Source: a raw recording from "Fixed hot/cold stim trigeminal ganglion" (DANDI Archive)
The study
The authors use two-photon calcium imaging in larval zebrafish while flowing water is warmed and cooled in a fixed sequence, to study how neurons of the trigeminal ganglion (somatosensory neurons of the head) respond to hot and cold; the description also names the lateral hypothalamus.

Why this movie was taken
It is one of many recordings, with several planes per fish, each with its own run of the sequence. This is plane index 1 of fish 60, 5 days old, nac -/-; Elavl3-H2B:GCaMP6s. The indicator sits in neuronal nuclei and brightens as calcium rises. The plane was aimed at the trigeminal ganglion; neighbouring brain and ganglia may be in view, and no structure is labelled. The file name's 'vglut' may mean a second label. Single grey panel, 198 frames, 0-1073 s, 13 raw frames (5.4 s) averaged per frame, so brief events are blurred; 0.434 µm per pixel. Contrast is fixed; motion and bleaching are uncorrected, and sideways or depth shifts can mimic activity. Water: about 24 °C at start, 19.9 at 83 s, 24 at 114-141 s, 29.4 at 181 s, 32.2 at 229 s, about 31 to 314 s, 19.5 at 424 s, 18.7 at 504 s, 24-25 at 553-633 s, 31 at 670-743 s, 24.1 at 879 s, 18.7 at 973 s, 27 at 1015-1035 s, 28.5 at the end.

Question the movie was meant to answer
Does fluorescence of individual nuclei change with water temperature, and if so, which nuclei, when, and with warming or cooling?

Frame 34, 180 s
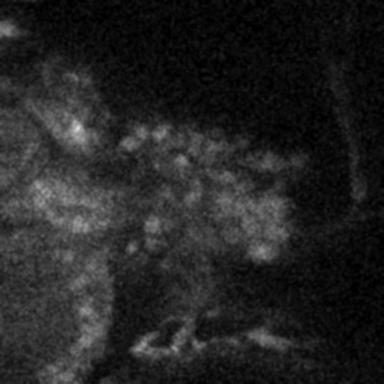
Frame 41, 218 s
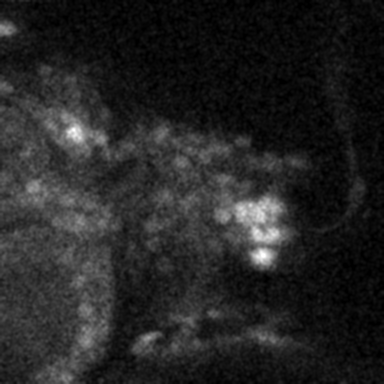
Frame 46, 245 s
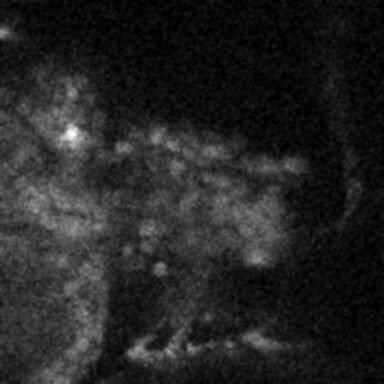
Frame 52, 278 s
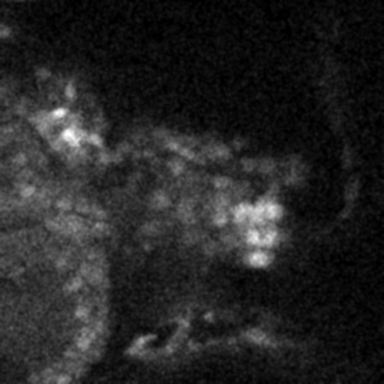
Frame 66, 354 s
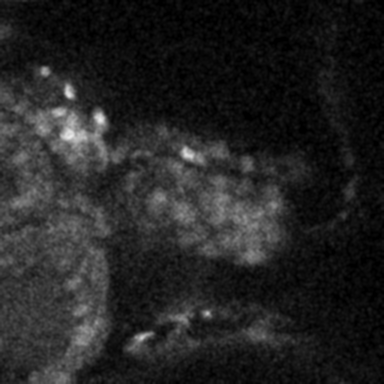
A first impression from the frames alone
Heat bursts of the lateral group are quasi-rhythmic, about 16-22 s apart. Seen: the burst times in the notes (174, 196, 218, 234, 256, 278, 300 s) are 4, 4, 3, 4, 4 and 4 frames apart. On the second plateau (659, 670, 686, 708, 724, 741 s) gaps are 2-4 frames. The group lights as a unit while wedge and brain edge barely change. The 196 s event was weak and involved only some members. Inference: heat may release a slow rhythm, such as repeated movement attempts or a shared burst trigger, instead of setting a steady rate. Cycling of the heater or pump is an equally serious explanation. Gaps are known only to one 5.4 s frame and cover few cycles, so regularity is unproven.

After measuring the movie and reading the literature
Heat-linked joint bursts are real, rhythm not shown
In one fish larva, a small patch of nerve cells at the side of the head brightens together again and again, mostly in hot water, but the spacing is not reliably regular, and whether movement of the fish, the water system or the cells themselves trigger it remains untested.

The cause of these bursts is untested: there is no tail record, paralysed control, pump log or raw frame here, and the strictest motion test failed to run.

What is seen is a compact group of nuclei at the lateral end of the larger cluster that brightens as a block. Ten of ten detected cells share the bursts (median r 0.84), surrounding tissue changes little, and resting tissue in four planes of this fish never reaches burst brightness. Fifteen of 19 bursts fall above 29 °C and none below 22 °C; over four recordings it is 40 of 60 and 2 of 60, but only 13 of 23 in the adjacent plane. Similar patches burst in 3 of 5 other movies. In fish 48 and 42 I chose the cells from burst frames, so that repeat is weaker.

The rhythm is not shown. The first reader's list stopped before bursts at 310, 321 and 337 s. With all peaks, plateau 1 is marginally regular (p about 0.03; 0.006 to 0.39 depending on threshold) and plateau 2 is not (p = 0.48). In the adjacent plane plateau 1 is not regular (p = 0.89) and plateau 2 is (p = 0.03), at 27 s rather than 18 s. Pooled p runs from 0.02 to 0.43. The 5.4 s averaging cannot make the bursts, but it blurs their timing enough that a weak rhythm cannot be excluded.

Movement is my leading inference, at about one half. Tissue outside the group is displaced more at bursts in 4 of 4 recordings, below p = 0.05 in 3 of 4, uncorrected, and in the adjacent plane a wedge spot co-fires. Warm larvae are known to swim more vigorously (PMC12151342). Against it, the shifts are about a tenth of a pixel, the first motion test was null in the main movie, and no wedge spot co-fires there.

The water system remains possible. Two of six recording pairs share burst times above chance (p = 0.01 and 0.03), but two planes of the same fish do not (p = 0.17), and warm-tonic spots do not rise with the bursts. Direct heat drive through a shared receptive field is also open.

The dataset record reports none of this and no source paper was found. The nearest paper opened, PMC10423815, reports strong spontaneous trigeminal peaks; what is left is a block of cells bursting together mostly in heat.

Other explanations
1. Internal slow rhythm of 16-22 s: about 0.07. For: main plateau 1 (CV 0.26, p about 0.03; 0.006 at threshold 0.10); Fisher over four windows p = 0.02-0.04 at thresholds 0.06-0.10. Against: Fisher p = 0.36-0.43 at 0.15-0.20; main plateau 2 and z0 plateau 1 look random; z0 plateau 2 is regular at a different mean, 27 s; autocorrelation peaks small and at different lags.
2. Heater, pump or flow events: about 0.15. For: fish 48 and fish 42 share 5 of 9 burst times (null 1.9, p = 0.01); main v fish 42 share 6 of 17 (null 3.6, p = 0.03). Against: the other 4 of 6 pairs are not above chance (p = 0.17-0.52), including two planes of the same fish (11 of 17, null 8.8, p = 0.17), whose traces show no positive lagged correlation above 0.34. Warm-tonic spots used as an internal thermometer do not rise with bursts (main r -0.37 to 0.18), though three or four in main are negatively correlated beyond about 2 null SD, unexplained and perhaps motion. Pump and heater logs and fine temperature were not available.
3. Directly heat-driven afferents with a shared receptive field or local coupling, no movement: about 0.25. For: compact group, heat preference, no wedge co-firing in main. Against: displacement at bursts; z0 bursts at 70 s in cooling water and at 1007-1062 s near 25-27 °C.
4. Depth or optical artefact: about 0.03.

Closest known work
Nearest: PMC10423815 (opened in passages): GCaMP6s imaging of 4-5 day zebrafish trigeminal, anterior lateral line and auditory neurons, with 'typical strong spontaneous calcium peaks' in trigeminal neurons. Same: cranial ganglia and spontaneous peaks. Left as new: a compact block bursting together, mostly in hot water.
PMC12151342 (opened): warm larvae swim with shorter interbout intervals and more vigour. Same: heat drives motor output. Differs: freely swimming; no ganglion recording in the passages read.
PMC9522796 (opened): neonatal mouse trigeminal ganglion ex vivo, about 1.9% correlated pairs, closer together than uncorrelated ones. Differs: pairs, 25 °C, no heat.
PMC12633415 (opened): zebrafish trpa1b trigeminal neurons respond to heat above 37 °C; 31.5 °C mildly aversive. Differs: no synchronous bursting in the passages read.
PMC8530527 (opened): posterior lateral line afferents change firing during swim bouts. Differs: rates roughly halve; other ganglion.
PMC5025543 (opened): 33 °C as a stressor; no neural data in the passages read.

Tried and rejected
First synchronous-set detector picked drift-dominated cells in main and z4; replaced by position-boxed groups. The boxed detector failed for fish 48 and 42, whose groups were seeded from burst frames seen by eye. First motion test: null in main, mixed in z0. Of three z0 co-active spots outside the lateral box, only one held when sampled at its centre (r = 0.76, 0.06, 0.10); two centres may have missed the cells. Brain-edge/eye-line motion test crashed, not rerun. The planes 3 and 4 absence is weak: plane 4's boxed set was dominated by one wide event near 266 s, not pursued. Averaging: 13 raw frames per image cannot create the brightness or the tight patch, but it hides order within 5.4 s, merges close bursts and imposes the 2-frame minimum gap, so regularity and exact synchrony cannot be settled from this excerpt. It is a single plane, not a projection. Raw frames were not available.

